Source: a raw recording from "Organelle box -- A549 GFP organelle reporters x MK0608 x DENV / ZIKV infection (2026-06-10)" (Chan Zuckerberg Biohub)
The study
Live A549 human lung adenocarcinoma cells carry one GFP organelle marker and one mCherry virus reporter. They are uninfected or infected with dengue or Zika virus, with MK-0608 (an inhibitor of viral genome replication) or DMSO vehicle, and imaged in 3D on a spinning-disk confocal every 6 h.

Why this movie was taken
It is one of 11 fields of well C3, dengue virus plus DMSO. Other wells with this marker are dengue plus 30 µM MK-0608, and uninfected with either DMSO or MK-0608. Fields of a well may overlap and are not independent replicates. Top left: GFP-G3BP1, a stress granule marker (maximum projection, perhaps not the cells' full depth). Top right: label-free phase, one plane. Bottom left: mCherry pAL40, a dengue infection sensor; from general knowledge, such sensors are anchored in the endoplasmic reticulum and enter the nucleus once cut by the viral protease. Bottom right: merge, GFP green, mCherry magenta. Four frames, 0, 6, 12 and 18 h after the first; filming began a few hours after virus addition, dose not given. 0.352 µm per pixel. Fixed contrast, gamma 0.7; bright parts can saturate. No bleaching, drift or focus correction. Cells can move, divide or detach unseen between frames.

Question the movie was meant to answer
Over 18 h with dengue virus and vehicle, do the distributions of G3BP1 and the infection sensor, or the cells' appearance, change, and in which cells?

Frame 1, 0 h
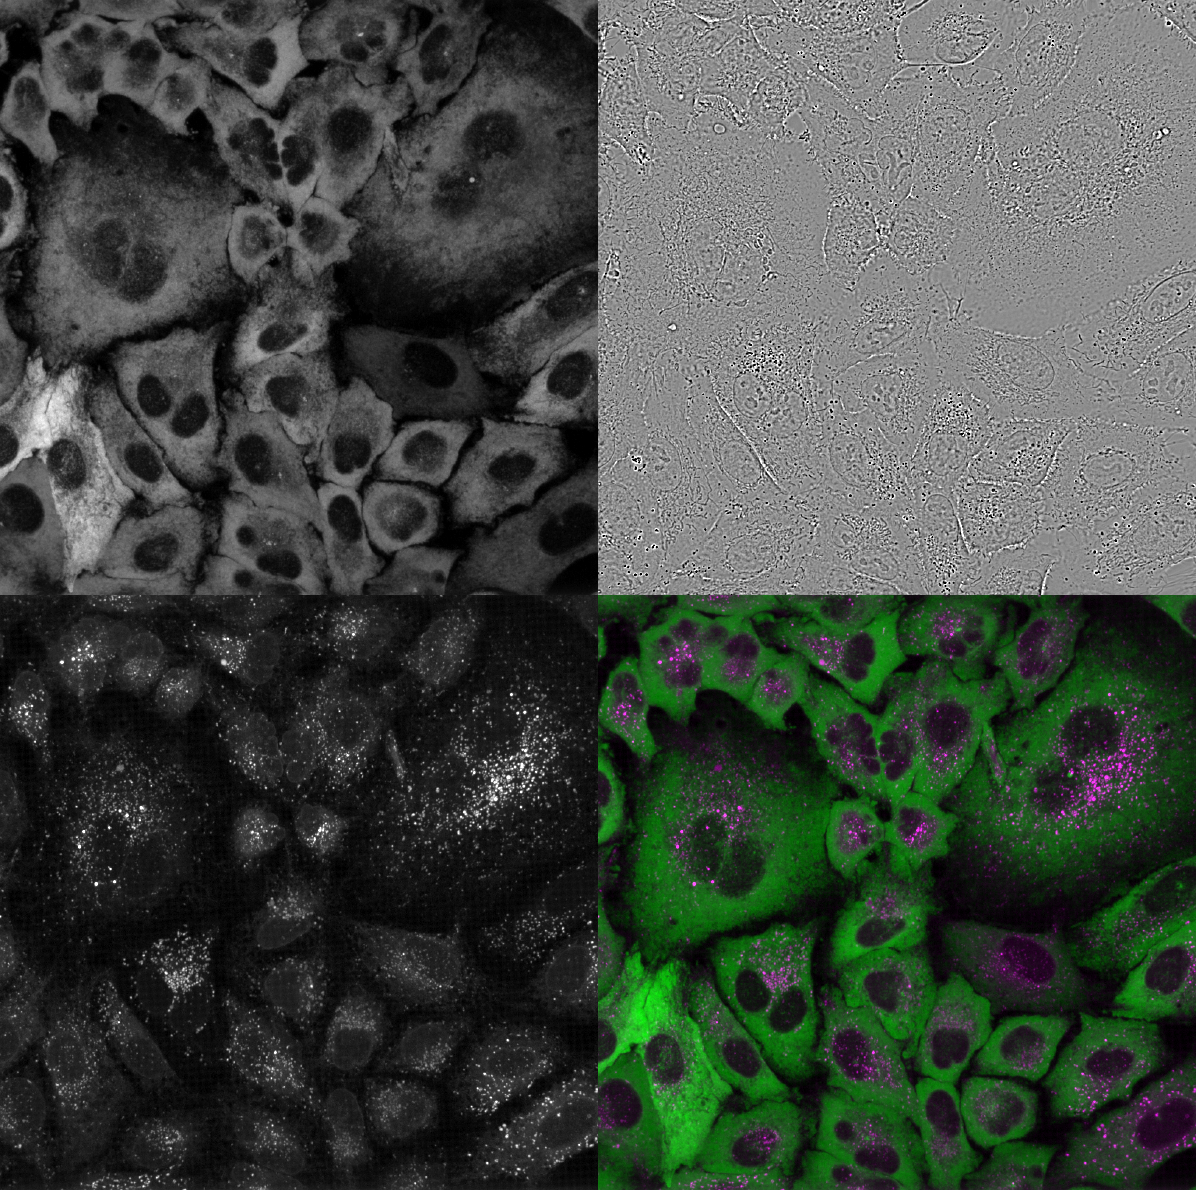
These A549 cells carry two readouts of how an infected cell handles translation and viral protease. G3BP1 is a cytosolic RNA-binding protein. When stress halts translation, for example when PKR senses viral double-stranded RNA, it condenses with stalled mRNAs into stress granules, although in Huh7 cells dengue suppresses this (PMC5225315). The pAL40 sensor should sit on the endoplasmic reticulum, where dengue makes its polyprotein, and move to the nucleus once the viral protease cuts it. With vehicle only, replication is free to proceed.

At this first time point the cells look unstressed: G3BP1 is spread through the cytoplasm and largely kept out of nuclei, with only rare specks and no cell filled with granules. Its level varies between neighbours, from one very bright cell to one dim one, probably reflecting reporter expression. The sensor has two pools: bright cytoplasmic puncta, often clustered beside the nucleus, over a dimmer haze that peaks in a rim around the nuclei, as expected for reticulum and nuclear envelope. The puncta may be lysosomes or aggregates holding mCherry; uninfected wells show them too, so they are not a sign of virus. No nucleus is filled above its surroundings; the dim-G3BP1 cell's nucleus stands out in the merge partly because little GFP masks it. Infection is therefore not yet evident. The monolayer is spread and attached, including two giant cells with large, lobed or multiple nuclei, and two small cells joined at a narrow contact, probably recent sisters.

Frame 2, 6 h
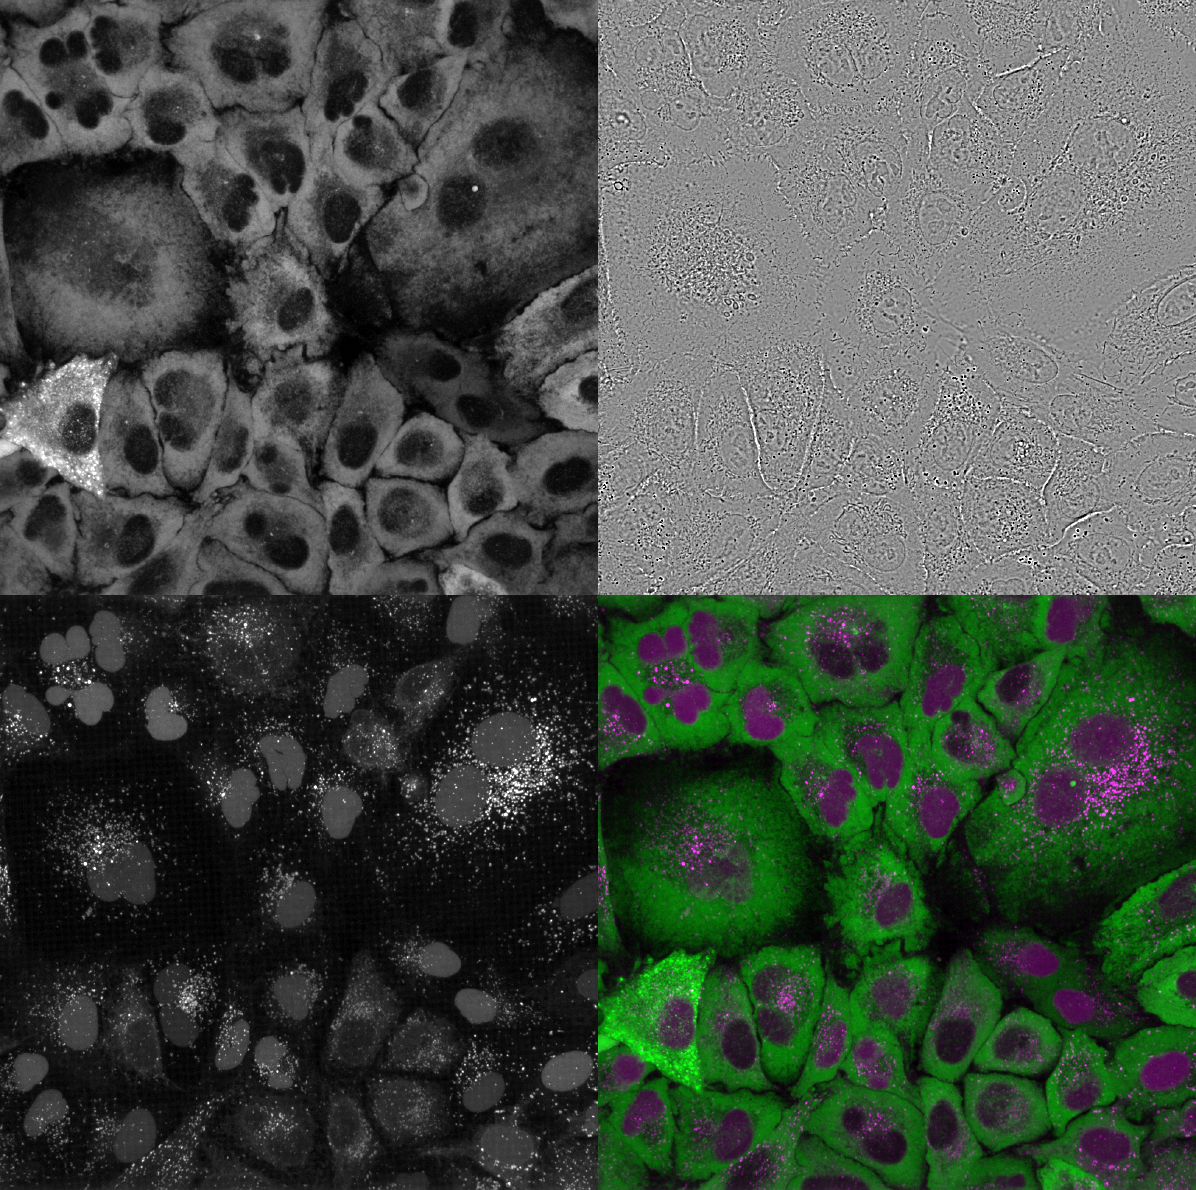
Dengue protease has probably become active in most of these cells during this interval. The sensor now fills many nuclei, including both nuclei of one giant cell and the lobed nuclei of others, while the diffuse cytoplasmic signal drops, as expected if cleavage frees mCherry from the ER. A minority, including a group among the lower cells, keep dark nuclei and hazy cytoplasm, so they are uninfected, later or below threshold. Puncta persist beside filled nuclei, which suggests they are a separate pool the protease does not release, probably lysosomal.

G3BP1 stays diffuse in nearly all sensor-positive cells, so viral protein production is not enough to assemble stress granules here. The exception is the brightest cell, whose cytoplasm is now packed with granules and whose nucleus has filled. Its high G3BP1 level may favour condensation, with infection a possible trigger. Where the dim cell had one nucleus there are now two smaller, sensor-filled ones, so it probably divided. The monolayer remains attached.

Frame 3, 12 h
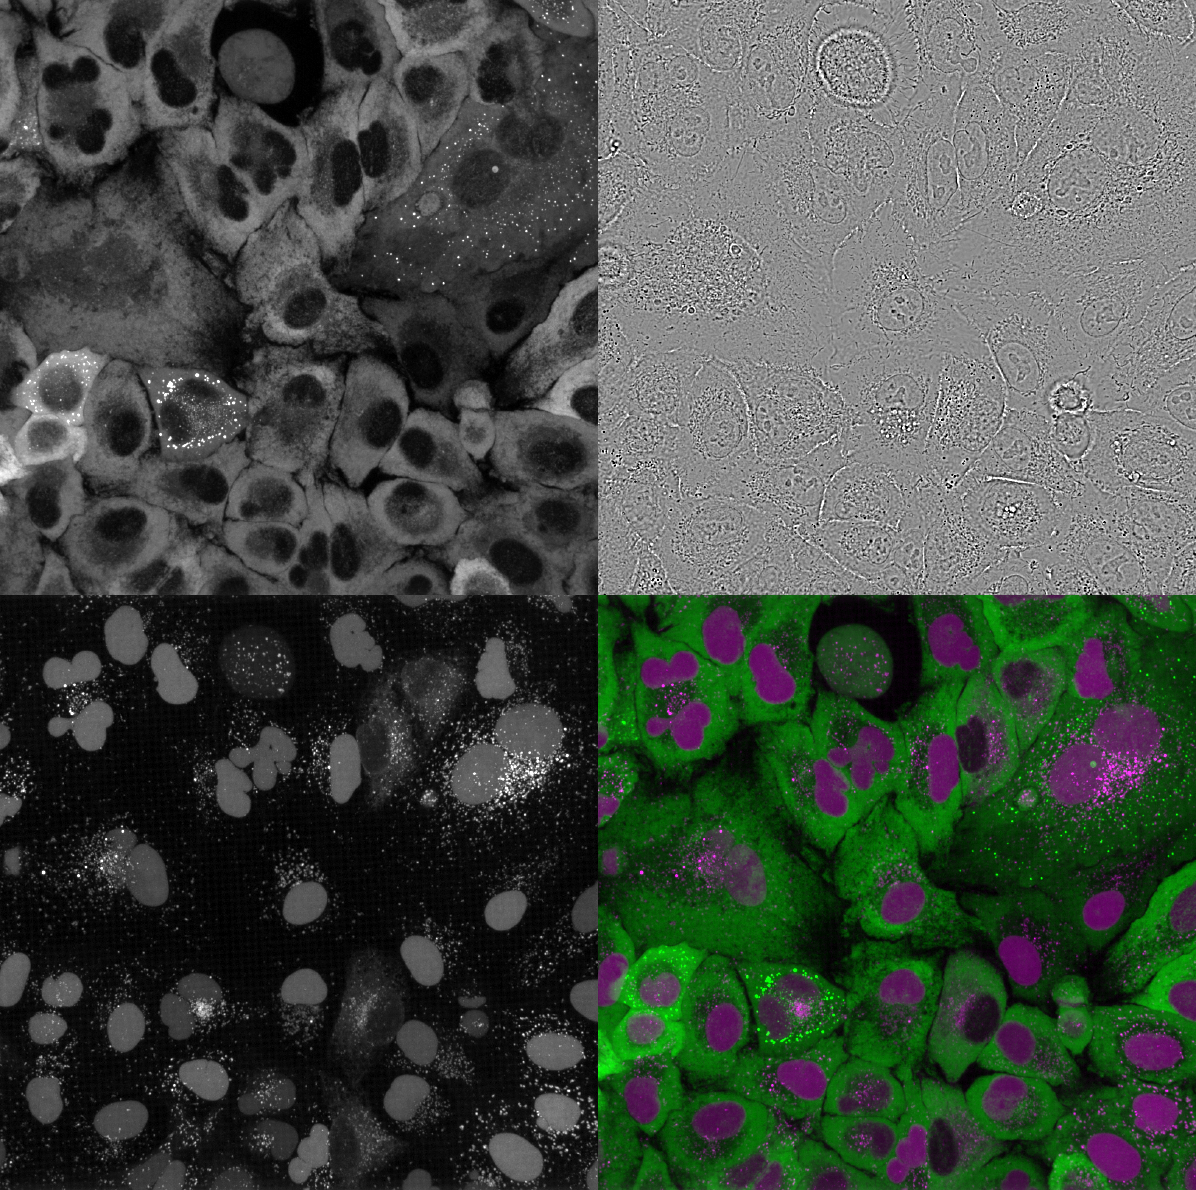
Viral protease activity has spread and deepened, and a few infected cells now gather G3BP1 into foci. The sensor fills nuclei among the lower cells that were dark at 6 h, leaving only a few hazy cells with dark nuclei. Nuclei already filled at 6 h have mostly brightened, by about half in both giant cells, so cleaved sensor kept accumulating.

G3BP1 has condensed into scattered foci in the upper giant cell, into larger granules around the edge of a binucleate lower cell, and in a cell or two at the field's margin. Neither the giant nor the lower cell was unusually bright before, so high G3BP1 is not required, weakening my earlier suggestion. PKR sensing of viral RNA is a plausible trigger for stress granules. Small round G3BP1 foci in A549 cells can instead be RNase L-dependent bodies, which do not need PKR (PMC7008361), and this marker alone cannot tell them apart. Most sensor-positive cells stay diffuse, so the response is rare or transient.

Two smaller bright cells now occupy the granule-packed cell's place, one with granules and one nearly without. They are probably its daughters, suggesting granules can dissolve or be shared unequally, although a bright neighbour at the field's edge could be one of them. At the top, a large cell with dark nuclei has probably rounded for mitosis, since G3BP1 is no longer excluded from a nucleus, though dying is possible. Near the dim-G3BP1 cells, two small cells, one of them rounded, are joined end to end with sensor in both nuclei, probably another recent division. The rest of the monolayer holds.

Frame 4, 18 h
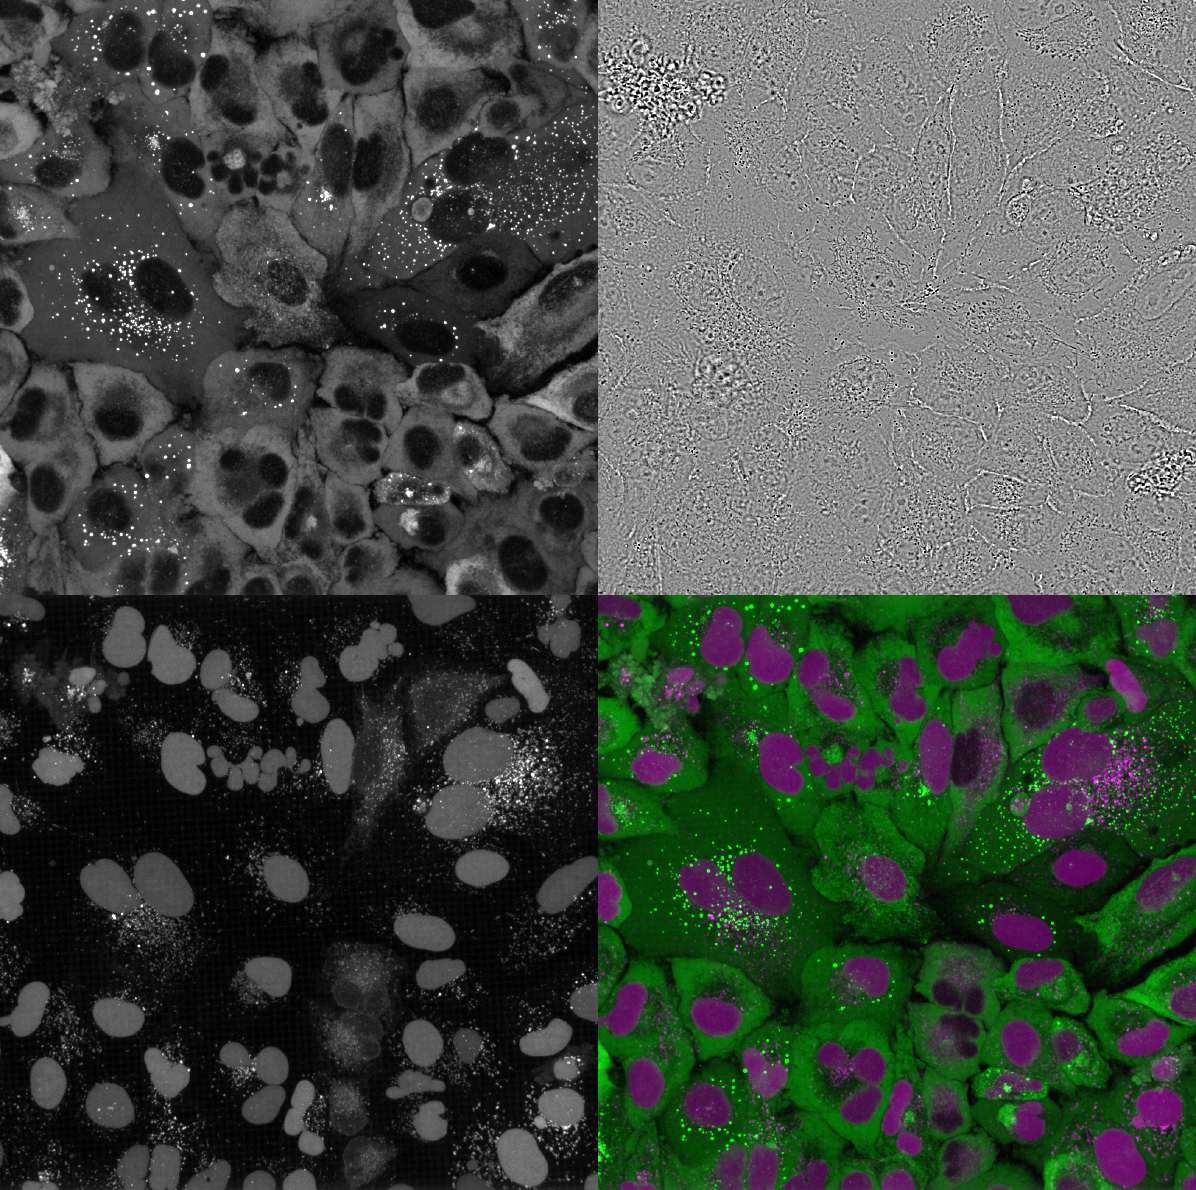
G3BP1 condensation has spread through many infected cells. It has newly formed foci around both nuclei of the left giant cell, in one dim cell right of centre and in several upper and lower cells, all with sensor in their nuclei. A few small lower cells instead hold compact bright clumps beside distorted nuclei, so the response takes more than one form. The right giant cell still has foci, so the response is neither as rare nor necessarily as transient as I suggested. Cells with dark nuclei and hazy sensor remain diffuse, linking condensation to infection. In other A549 work dengue raises eIF2α phosphorylation through PKR only after about 12 h of infection (PMC10653888), which could explain the delay after protease activation; RNase L activation would also fit the many small round foci. Yet many sensor-positive cells stay diffuse, perhaps through viral restraint or differing viral load. Filling itself has levelled off: nuclei filled earlier are hardly brighter. Where two dark-nucleus lower cells stood there are now four, probably through division.

The rounded cell has probably divided, since two spread cells with sensor-filled nuclei lie near its place. An upper cell whose nucleus was already deeply lobed now holds a chain of about ten small, sensor-filled nuclei or lobes, so the nucleus has broken up further, with or without a faulty mitosis. Two cells are probably dying: a large blebbed, granular mass with sensor-bright nuclear fragments at the upper left, where a multinucleate cell had stood, and a smaller one among the lower cells. Most of the monolayer remains attached.

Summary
In most cells of this field, dengue's protease becomes detectable hours before G3BP1 condenses. At 0 h, G3BP1 was diffuse, the sensor lay in cytoplasmic puncta and a haze rimming the nuclei, and no nucleus was filled. By 6 h the sensor had filled most nuclei, as expected if viral protease releases mCherry from the endoplasmic reticulum, yet only the brightest G3BP1 cell was packed with granules. By 12 h more nuclei were filled, earlier ones were mostly brighter, and G3BP1 had condensed in a giant cell, a lower cell and a few others. By 18 h filling had levelled off while bright G3BP1 foci rose about fourfold, in many sensor-positive cells including the second giant cell.

The delay fits a model in which viral double-stranded RNA accumulates, PKR halts translation and stalled mRNAs condense with G3BP1: in other A549 work dengue raises PKR-dependent eIF2α phosphorylation only after about 12 h (PMC10653888). None of those steps is seen here, and the small round foci could partly be RNase L-dependent bodies (PMC7008361). Late conversions may reflect slow infection as well as spread between cells. Divisions probably continued, and most of the monolayer remained attached, with two probable dying cells at 18 h.

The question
Yes, both distributions change. The sensor moves to most nuclei, mainly between 0 and 6 h, with further cells by 12 h. G3BP1 goes from diffuse to granular in one cell at 6 h, several at 12 h and many at 18 h. Foci appear in cells with sensor in their nuclei, while the clearly dark-nucleus cells stay diffuse, as do many sensor-positive ones. Cell appearance changes less: one large cell rounds and a small joined pair appears at 12 h, and a further broken-up nucleus and two blebbed masses appear at 18 h. Two uninfected DMSO fields show almost no filled nuclei and no rise in bright foci over 18 h, so both changes go with infection. In two dengue fields with MK-0608 the nuclei fill about 6 h later and fewer foci form, so the drug delays rather than abolishes the sensor response there. One MK-0608 cell had foci before its nucleus visibly filled, so the order is not fixed. The cause of condensation stays open, these are few fields from single wells, and 6 h gaps limit tracking and could hide foci that come and go.

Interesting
1. Probable sisters differ in stress response. Of the dim-G3BP1 pair, both sensor-positive from 6 h, only one has granules at 18 h. This could mean a stochastic threshold, or granules that pulse out of phase. Confidence is moderate, because lineage is inferred from position and brightness. Imaging every few minutes, then staining double-stranded RNA, phospho-eIF2α and PABPC1, would separate these and test for RNase L-dependent bodies.

2. Sensor-negative cells lie in small groups beside filled neighbours. The lower group goes from two cells at 12 h to four at 18 h, so it is probably partly a clone. These cells show sensor around their nuclei, so it is present to be cut; they could be uninfected, interferon-protected or slow. Confidence in the grouping is moderate, in its cause low. Lineage tracking, viral antigen staining and interferon blockade would test it.

3. One cell at 18 h holds a chain of small nuclei or lobes, all filled with sensor, so their envelopes probably still retain imported protein, which argues against late apoptosis. Its nucleus was already lobed at 0 h and deeply lobed by 12 h, and uninfected wells also contain cells with several small nuclei, so a viral role is doubtful. Faster imaging with a histone label, plus counts in uninfected cells, would test it.

